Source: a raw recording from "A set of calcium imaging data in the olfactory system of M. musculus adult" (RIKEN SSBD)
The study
The dataset is in vivo two-photon GCaMP imaging of sensory neurons, their axon terminals in glomeruli, and mitral/tufted cells in adult mice. It compares activity during nasal airflow and during odors at several dilutions.

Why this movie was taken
It is one trial of a concentration series that also includes weaker dilutions, a valeraldehyde mixture and a no-odor blank. A living, tracheotomized mouse is artificially sniffed, one cycle per 0.6 s (inferred). GCaMP3 reports calcium in mitral/tufted cells (dendrites in glomeruli, inferred). The odor, inferred from the file label, is a mixture containing benzaldehyde, 1:300, proportions unknown. Onset at about 55 s is inferred from other sampled trials, not recorded; the offset is not given. Both panels show the same 509 x 24 µm strip, 0.66 µm per pixel. Top: fluorescence, lightly smoothed. Bottom: dF/F against the mean of 48-53 s (4 µm blur): black no change, red +30%, yellow +80%, white +150% or more, blue -25%, cyan -50%. There are 207 frames, 0.106 s apart, each the mean of 3 scans, from 48.0 to 69.8 s of a 73 s recording. Motion and bleaching are not corrected, and detector offset is not subtracted.

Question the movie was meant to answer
Does calcium in this strip change around the inferred odor time, and if so where, when and in which direction?

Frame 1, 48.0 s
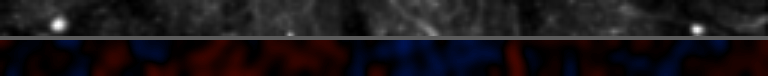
Mitral and tufted cells, the output neurons of the olfactory bulb, are at rest here, with only small calcium fluctuations before the inferred odor onset. Each typically sends one apical dendrite into a single glomerulus, where it is excited by sensory axons that share one odorant receptor. Periglomerular and short-axon cells can inhibit this input within and between glomeruli, and granule cells inhibit the output cells deeper down, so an odor can raise calcium in some glomeruli and lower it in others. Many sensory neurons also respond to airflow, so artificial sniffing alone can drive rhythmic activity. The concentrated benzaldehyde mixture will test what odor adds to that background.

The strip crosses patches of dendritic neuropil roughly 100 µm wide, probably glomeruli, separated by darker gaps that may be vessels or unlabelled tissue. Two compact bright profiles about 10 µm across could be cell bodies or thick dendrites cut in cross-section; their brightness may reflect sensor content rather than firing.

One broad patch sits slightly above its 48–53 s mean while its neighbour sits slightly below. Such opposite deviations could reflect different sniff-phase timing, but noise or slight tissue motion explains them equally well in a single frame.

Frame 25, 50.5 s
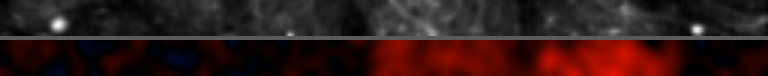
Mitral and tufted dendrites in two neighbouring neuropil patches, probably separate glomeruli, raise their calcium together about 4.5 s before the inferred odor onset. GCaMP3 rises across nearly the full width of each patch, more strongly in the one farther from the dark gap at mid-strip, where it averages about +18% and reaches +25% in places; the nearer one averages about +13%. Both were near or below their mean 0.3 s earlier, so the rise is fast. The other half of the strip barely changes and the compact bright profiles hold their position, which argues against global brightening or a large tissue shift.

Filling a whole patch suggests sister cells activated together. Shared sensory input, external tufted cell bursts and dendritic coupling can all synchronize them. Airflow is a likely driver: the nearer patch also rose at 48.1, 48.7 and 49.4 s, steps of about 0.6 s, and this burst falls two cycles later. In other work air movement alone drives about half of mouse and rat glomeruli [PMC13116878]. The cycles differ in size, and the farther patch joins some of them only weakly, so the drive to each glomerulus varies from sniff to sniff. An odor response must exceed these pre-odor transients or outlast them.

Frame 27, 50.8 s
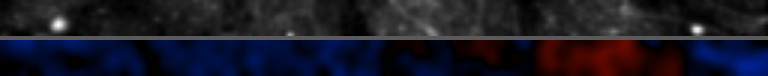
The mitral and tufted cell burst in the two neighbouring patches is ending, still well before the inferred odor time. Within about 0.2 s, GCaMP3 in the patch nearer the mid-strip gap returns to its mean, while the other patch drops from about +18% to +7%. In cortical slices GCaMP3 takes about 0.2 s to lose half its signal after a short spike train [PMC3465963], so calcium entry probably stopped near the 50.5 s peak. The patch that rose higher also stays elevated longer, as a larger transient would, although longer firing there is possible.

This brief rise and fall fits a burst within one 0.6 s sniff cycle, perhaps cut short by waning sensory input or periglomerular inhibition.

The rest of the strip dips by about 5%, including the dark mid-strip gap. Some of this could be a trough between sniffs in several glomeruli, but a drop that includes the gap also suggests slight focus change or falling out-of-focus fluorescence. Selective inhibition is not needed to explain it, and it slightly exaggerates the patches' decline.

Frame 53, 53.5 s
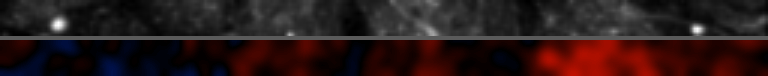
Mitral and tufted cells keep pulsing with the sniff before the inferred odor onset, and each glomerulus follows the rhythm with its own strength and timing. GCaMP3 in the farther patch rises at 51.2, 51.8, 52.3, 53.0 and 53.5 s, close to 0.6 s apart, but by amounts that vary from about 2% to the +15% reached now, 0.2 s after a trough. The nearer patch peaks at nearly the same moments, stronger than its neighbour at 51.2 and 52.9 s and weaker at 53.5 s. Differing strengths support separate glomeruli, each with its own receptor input and local inhibition.

Across the mid-strip gap a third patch also pulses at this period, only about 5% high and roughly 0.1 s earlier. Different sniff phases in neighbouring glomeruli are expected if airflow and local circuits set each one's timing, and they argue against tissue motion or focus as the common source. The regular period makes airflow, delivered by artificial sniffing, a much better explanation than spontaneous bursting.

Dips below the mean are troughs between pulses. An odor response must exceed this rhythm, which stays below about 20%, or break its pattern.

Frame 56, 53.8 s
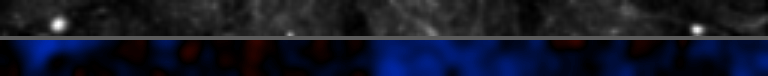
Mitral and tufted cells in the farther patch end their burst and fall into the trough of the sniff cycle, still before the inferred odor onset. Their GCaMP3 falls stepwise from about +15% to about the 48–53 s mean within roughly 0.3 s, half a sniff cycle. That is close to GCaMP3's own decay, so calcium entry probably stopped near 53.5 s as airflow-driven input waned.

The nearer patch, which had risen only weakly, sinks to about 9% below its mean, and nearly 15% in places. This dip ends sharply at the mid-strip gap and the neuropil beyond stays near baseline, so shared background loss alone cannot explain it. The mean includes earlier bursts, so a trough between them reads as negative without active suppression; periglomerular inhibition could deepen it, but the trace cannot separate the two.

Neuropil around the bright profile at the opposite end also dips slightly, possibly another glomerulus in its trough or slight tissue movement. An inhibitory odor response would have to outlast such troughs.

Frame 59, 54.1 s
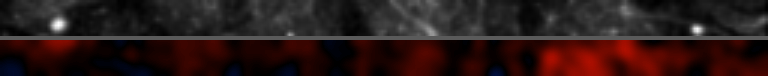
Mitral and tufted cells in the farther patch fire again one sniff after their last burst, as expected if airflow is the driver. GCaMP3 there climbs from about its mean to about +14% within 0.2 s, peaking about 0.6 s after the 53.5 s high and at a similar height.

The nearer patch peaks at the same moment but reaches only about +4%, after starting from a deeper trough. Such a brief dip fits a trough better than sustained inhibition. Its weaker recovery probably reflects weaker airflow input on this sniff or stronger local inhibition.

Neuropil in the other half also rises by about 3–6%. Patches there have pulsed faintly at the same period throughout, so this is probably weak sniff-driven activity, although a small focus change could contribute. At about 0.9 s before the inferred odor onset, with unchanged amplitude, nothing here requires odor.

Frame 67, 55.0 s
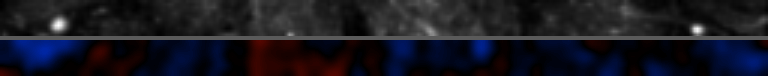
Mitral and tufted cells in the farther patch fire once more at the next sniff, a little more weakly, and no clear odor response is visible by the inferred onset. Their GCaMP3 falls from about +14% to about its mean by 54.5 s, peaks again near +9% at 54.7 s, then returns to or slightly below its mean by 55.0 s. The highs at 53.5, 54.1 and 54.7 s keep the 0.6 s sniff period. The smaller peak probably reflects fewer spikes or less synchronized input.

The nearer patch rises only from about 6% below its mean back to it, so its response to each sniff is unreliable. Across the mid-strip gap, a third patch, perhaps another glomerulus, is about 6% up at 54.7 s, dips at 54.9 s and is about 4% up again at 55.0 s. These changes lie within its pre-odor range, so they cannot yet be called odor-evoked.

Around the bright profile at the opposite end, fluorescence dips at 54.5–54.6 s, recovers by 54.8 s and dips again at 55.0 s. A sniff-linked rhythm fits this better than inhibition, though slight movement beside so bright an object could add to it.

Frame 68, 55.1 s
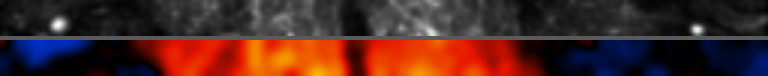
Mitral and tufted cells on both sides of the mid-strip gap now activate together, probably the start of the odor response. Within 0.1 s, mean GCaMP3 jumps from near baseline to about +48% in the third patch, +36% in the nearer patch and +30% in the neuropil outside the third patch, far above pre-odor pulses that never passed +20%. The change spans about 120 µm on one side and 100 µm on the other. The gap rises much less, the bright profiles stay put and the outer neuropil remains near or below its mean. Motion or global brightening would not give that pattern.

The sharp step between the third patch and its outer neighbour suggests that more than two glomeruli are recruited. Odor binding several receptor types, with strong convergent sensory input, could do this; external tufted cells and dendritic coupling may help synchronize sister cells.

The rise comes about 0.4–0.5 s after the last small pulses, when the upstroke of the next sniff is due, as expected if odor reaches the receptors with that breath of air. The nearer patch also jumps once in this series' no-odor trial, so its part may be triggered by flow switching or residual odor; the other two patches do not respond there. Persistence must still be shown.

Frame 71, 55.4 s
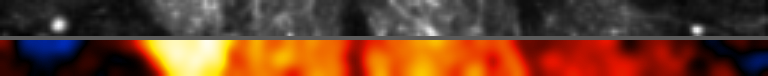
Mitral and tufted cells now respond far beyond their pre-odor rhythm, and the glomeruli separate in strength and timing. Averaged over each patch, GCaMP3 peaks at about +73% in the third patch and +63% in the nearer one by 55.2–55.3 s, then eases to about +50–55%. The neuropil outside the third patch goes from +30% to about +107% by 55.3 s and is still climbing, near +120%, at 55.4 s. Its sharp borders suggest a fourth glomerulus, probably with stronger receptor input. The early decline elsewhere could reflect the end of a sniff's input or periglomerular inhibition.

The farther patch climbs only at 55.3–55.4 s, to about +22%. Its next airflow pulse was due near 55.3 s, but this rise comes slightly later and already exceeds its largest pre-odor burst, so it is probably more than the background rhythm. Odor is not the only candidate: this patch also responds, later than the nearer one, in the series' no-odor trial.

Neuropil by the bright profile at the opposite end stays low, but it was already dipping before this response, so odor-evoked inhibition is unproven.

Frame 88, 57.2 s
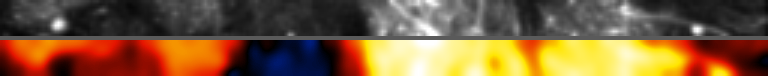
Mitral and tufted cells now diverge sharply by glomerulus. Between 55.7 and 56.0 s, GCaMP3 in the nearer and farther patches jumps from about +28% to about +95–110%, and then both swing with every sniff, peaking near 56.0, 56.7 and 57.2 s at about +95–117% with troughs near +80%. The first jump comes one to one and a half sniffs after onset, so later odor sniffs probably bring stronger receptor input. In the series' no-odor trial these two patches also rise, but to no more than about +44%, so odor probably adds most of the rise, on top of a flow change or residual odor. A thin process leaving the farther patch brightens with it, probably a dendrite of a responding cell.

The fourth patch peaks near +138% at 55.7–55.9 s, then declines to about +50%. The third falls steeply, crosses its mean near 56.5 s and settles only about 4% below it, with no sniff pulses left. Its fall is about as fast as GCaMP3 itself decays, so calcium entry probably stopped. Lost or adapting sensory input could do this, as could inhibition through periglomerular or short-axon cells.

Neuropil at the opposite end rises to about +43% and then fades in pulses, so its earlier dip was not lasting inhibition.

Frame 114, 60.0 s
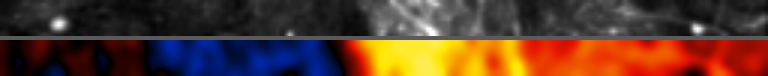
Mitral and tufted cells sort into sustained, sniff-paced excitation and silence, depending on glomerulus. GCaMP3 in the nearer patch peaks near +105–117% every 0.6 s, with troughs near +80%, implying strong firing renewed by each sniff over a high floor; its +75% at 60.0 s is one of these troughs. The farther patch follows the same beat, but its peaks shrink from about +96% at 57.8 s to about +67% at 59.6 s and its troughs to about +40%, as expected if its input adapts.

The fourth patch slides from about +50% through baseline near 58.9 s to about 11% below its mean, losing its pulses on the way. This fall is slower than GCaMP3 decay, so its input probably wanes gradually. The third patch sinks slowly from −4% to −10% and stays flat, deeper than any pre-odor trough.

Losing both the tonic level and the sniff pulses suggests that sensory drive itself fails to reach these cells. In other mouse experiments, suppressed mitral/tufted calcium nearly always came with reduced glutamate input, with little sign of lateral inhibition [PMC8059884]. Receptor adaptation or inhibition of sensory terminals are therefore as likely as direct inhibition of the output cells. Opposite-end neuropil still pulses as it fades to about baseline, arguing against strip-wide bleaching.

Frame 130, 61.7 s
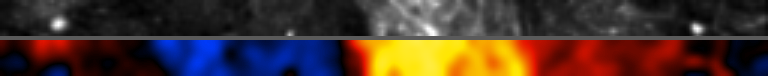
Mitral and tufted cells in the nearer patch keep firing strongly more than 6 s after the first jump, while those in the farther patch gradually lose drive. GCaMP3 in the nearer patch still peaks with the sniff at about +108% at 60.3 s and +101% at 60.8 s, with troughs near +76%, but at 61.0–61.5 s it holds near +95–101% without the expected trough, then drops to +76% by 61.7 s. The missing trough could reflect a changed sniff or longer firing; the movie records neither airflow nor odor delivery. The farther patch slips from a +45% peak to about +17%, still pulsing, which fits adapting receptor input or growing inhibition. The neuropil at its outer edge nears baseline at 61.7 s.

The third and fourth patches stay low without rebound, about 12% and 17% below their means, and neither shows the sniff pulses of about 4% it had before odor. Their level is deeper than any pre-odor trough, so losing airflow peaks alone does not explain it; tonic firing has probably stopped or fallen too. In the fourth patch this follows the strongest early excitation, which suggests delayed inhibition or exhausted sensory input.

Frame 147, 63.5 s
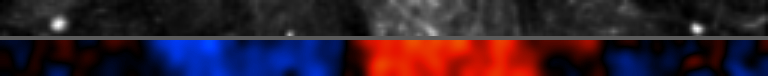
Mitral and tufted cells in the nearer patch are now losing excitation while still following the sniff. Their GCaMP3 drops from about +72% at 62.0 s to about +45% at 62.3 s, then alternates between partial recoveries at 62.6 s (+61%) and 63.1 s (+50%) and lower values, reaching about +31% by 63.5 s. The highs, roughly 0.5–0.6 s apart, fit each sniff renewing calcium entry over a falling floor. Odor clearing could cause this, as could receptor adaptation or growing inhibition. The offset is unrecorded, but the raised activity in the series' no-odor trial also ends close to 62 s, so delivery probably stopped near then.

The farther patch reaches about baseline by 62.3–62.6 s, then pulses at 63.1 s to about +14%, and +30% in places, and falls back. That resembles its pre-odor bursts, so airflow drive may be re-emerging as its odor response ends.

The third and fourth patches stay about 12% and 19% below their means, still without sniff pulses or rebound. In the no-odor trial the same patches stay near their means over this period, so bleaching is an unlikely cause. If odor has ended, their suppression outlasts it.

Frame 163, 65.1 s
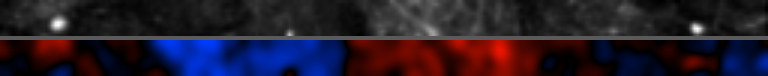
Mitral and tufted cells in the nearer patch keep pulsing as their excitation drains away. Averaged over the patch, GCaMP3 peaks at about +44% at 63.8 s, +40% at 64.3 s and +29% at 64.8 s, while the troughs sink from about +31% to +13% by 65.1 s. Falling peaks and troughs suggest that each sniff brings less calcium entry and that tonic firing is fading too. Odor clearance, receptor adaptation and inhibition remain possible causes. The decline is uneven: the interior nears +11% while the side toward the farther patch stays higher, near +17% and up to +27%, perhaps because different cells' dendrites recover at different rates.

The farther patch rises to about +8–14% at nearly the same moments and dips at 64.6 s, consistent with shared sniff timing around a nearly restored baseline.

The third and fourth patches remain about 12% and 19% low and flat, although these sniffs still drive both other glomeruli. Neighbouring regions hover near baseline, so uniform bleaching explains this poorly. Their sensory input has probably not recovered, or lasting inhibition still holds the cells down.

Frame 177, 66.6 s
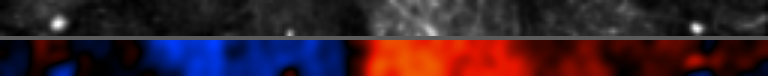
Mitral and tufted cells in the nearer patch answer one sniff with a much larger pulse than the last. Their GCaMP3 peaks at about +27% at 65.6 s and +24% at 66.1 s, with troughs near +11–13%, then jumps within about 0.2 s to +40% beside the mid-strip gap and +28% farther away. Larger or more synchronous sniff input, residual odor or waning inhibition could drive this; steady odor clearance or adaptation alone would not. The pulse is about three times this patch's strongest pre-odor burst, but whether it starts a lasting recovery is unknown. The highs lie 0.5–0.6 s apart, as the inferred sniff rate predicts.

The farther patch fluctuates weakly around baseline and rises to about +9% at 66.6 s, as expected if timing is shared but drive is smaller.

The third and fourth patches remain about 12% and 19% low and without pulses throughout, so whatever re-excites the nearer patch does not reach their cells.

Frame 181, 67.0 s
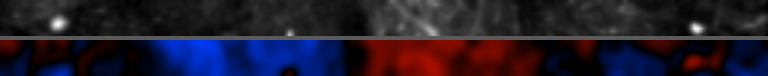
Mitral and tufted cells in the nearer patch complete one strong burst rather than beginning a lasting recovery. Their mean GCaMP3 peaks at about +39% at 66.7 s, near +50% in places, then falls to about +13% by 67.0 s. That rapid fall is near the sensor's own decay, so calcium entry probably slowed sharply after the peak as sniff-driven input waned, perhaps with help from periglomerular inhibition. The peak comes about 0.6 s after the 66.1 s high, which fits the inferred sniff rate well.

The return to the previous trough suggests variable input from sniff to sniff over a small residual excitation, without a renewed sustained response. The farther patch rises to about +13% at 66.7 s and slips to or slightly below its mean by 67.0 s, consistent with shared timing but weaker drive.

The third and fourth patches stay about 12% and 18% low and flat through both phases, so their suppression is still not relieved.

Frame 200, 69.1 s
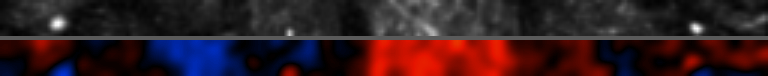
Mitral and tufted cells in the third and fourth patches begin to pulse again after about 10 s of silence, while the nearer patch settles into small sniff pulses. GCaMP3 in the fourth patch lifts from about 18% below its mean to −9% at 68.1 s and −7% at 68.7 s, falling back to about −14% to −18% after each; these lifts are 0.6 s apart. The third patch wavers up to about −7% at 68.0–68.1 s, −3% at 68.6 s and −1% at 69.1 s. Sniff-driven input probably reaches both glomeruli again, at first from a suppressed floor.

The nearer patch peaks at about +21–25% at 67.4, 67.9, 68.5 and 69.1 s, close to 0.6 s apart, and falls to +6–10% between, so little tonic firing probably remains. The peaks are nearly twice its strongest pre-odor burst; residual odor or altered inhibition may still boost its sniff input. The farther patch only returns to baseline at 67.9 s and rises about 5% at 68.5 and 69.1 s.

The fourth patch's lifts come about 0.2 s after the nearer patch's peaks, as that patch's calcium falls. A later sniff phase or inhibition from its active neighbour could both give this order.

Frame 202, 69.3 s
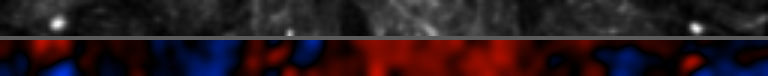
Mitral and tufted cells in the fourth patch fire their third pulse since suppression began to lift, while the nearer patch ends its own. GCaMP3 in the fourth patch rises over about 0.2 s from about 14% to 6% below its mean, 0.6 s after its last lift. The third patch has already peaked, at about +4% at 69.2 s, its first clear rise above the mean since the early odor response. Meanwhile the nearer patch falls from about +25% to +15%, and the farther one slips toward its mean, so strip-wide brightening cannot explain the recovery.

The three glomeruli answer one sniff in sequence: the nearer patch, then the third about 0.1 s later, then the fourth about 0.1 s after that. Returning sensory input with a different delay in each glomerulus would do this. Less lateral inhibition as the nearer patch quietens could also help the fourth patch, whose last three lifts all came on the nearer patch's downstroke. Because the third patch's pulses are growing, recovery is probably under way there; in the fourth, pulses have returned but the low floor remains.

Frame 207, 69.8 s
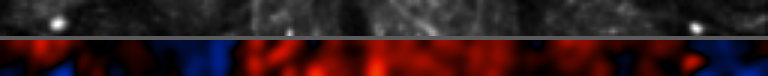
Mitral and tufted cells in the third patch climb out of their long suppression on another, larger sniff pulse. After sinking only about 3–5% below its mean at 69.5–69.6 s, its GCaMP3 reaches about +7% at 69.7 s and +14% at 69.8 s, with spots near +25%. Its successive peaks, near −3%, +4% and now at least +14%, come about 0.6 s apart, so each sniff evokes a larger response. The nearer patch peaks at about +18% at 69.7 s, about 0.6 s after its 69.1 s high, and the farther patch swings from about −5% to +7%, so sniff-driven input probably reaches all three.

The fourth patch is at its trough, about 14% below its mean, when the others rise at 69.7 s, then lifts to about −7% as the nearer patch starts to fall. This patch keeps a later phase over a floor that is still low, so its input or tonic firing has only partly returned. The third patch rising with the nearer one argues against simple moment-to-moment lateral inhibition between those two.

The excerpt ends with pulses largely replacing sustained odor excitation; the third patch is still rising, so how far it recovers is unknown.

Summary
Mitral and tufted cells pass each glomerulus's receptor input to the rest of the brain, under local inhibition. From 48 to 55 s, their dendrites in several patches (probably separate glomeruli) pulsed every 0.60 s, by about 5% on average and never above +20%, as expected from airflow at each sniff. At 55.1 s, the nearer, third and fourth patches jumped together. The third peaked near +73% at 55.2 s and the fourth near +138% at 55.7–55.9 s; the nearer and farther patches surged at 55.7–56.0 s.

Responses then diverged. The nearer patch stayed near +100% until about 61.5 s, still pulsing with most sniffs, and the farther faded in pulses to baseline by about 62.5 s. The third fell below its mean by about 56.6 s and the fourth by 58.9 s; they settled about 12% and 19% low and lost their sniff pulses entirely. From about 68 s both pulsed again. The third patch passed its mean at 69.2 s and reached +14% at 69.8 s, while the fourth stayed below its mean.

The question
Yes, calcium changes at the inferred odor time, in both directions. Excitation begins at 55.1 s beside the mid-strip gap and spreads by 56.0 s. By 60.0 s the nearer and farther patches are strongly raised while the third and fourth are low; at 66.6 s the nearer is still raised and the third and fourth are low. The 48.0 and 54.1 s frames show the weaker pre-odor rhythm.

The series' no-odor trial helps with cause. There the third and fourth patches keep only their sniff rhythm, with neither excitation nor lasting suppression, so both effects here are probably odor-driven. Similar early excitation and late suppression appear in these patches in the three other odor trials examined. Bleaching is an unlikely explanation, since the no-odor trial shows no such deficit. The nearer and farther patches do respond without odor, up to about +44%, from 55.6 to about 62 s. A flow change or residual odor may therefore account for part of their response here, and delivery probably ended near 62 s. Times remain inferred, and each condition is one trial.

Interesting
1. The third and fourth patches lost their sniff pulses as well as their tonic level. Failing sensory input, through receptor adaptation or inhibition of sensory terminals, explains both simply; direct inhibition by periglomerular or short-axon cells could contribute. Elsewhere, suppressed mitral/tufted calcium nearly always came with reduced glutamate input [PMC8059884]. The silence is clear here, its cause uncertain. Imaging sensory terminals and output dendrites together would separate these.

2. Dilution changes the third patch's pattern. At 1:2700 its sniff pulses continue until about 62 s before it is suppressed, while here at 1:300 it pulses briefly and falls silent. Stronger odor may adapt or silence its sensory neurons faster. Confidence is moderate; repeats at each dilution with recorded odor and airflow would test it.

3. Recovery came in sequence within each sniff: the fourth patch rose about 0.2 s after the nearer one, although before odor the two peaked together. A slower-recovering input or inhibition from the active neighbour could delay it. Confidence is low, with only about four late cycles. Longer recordings and silencing of short-axon cells could test it.

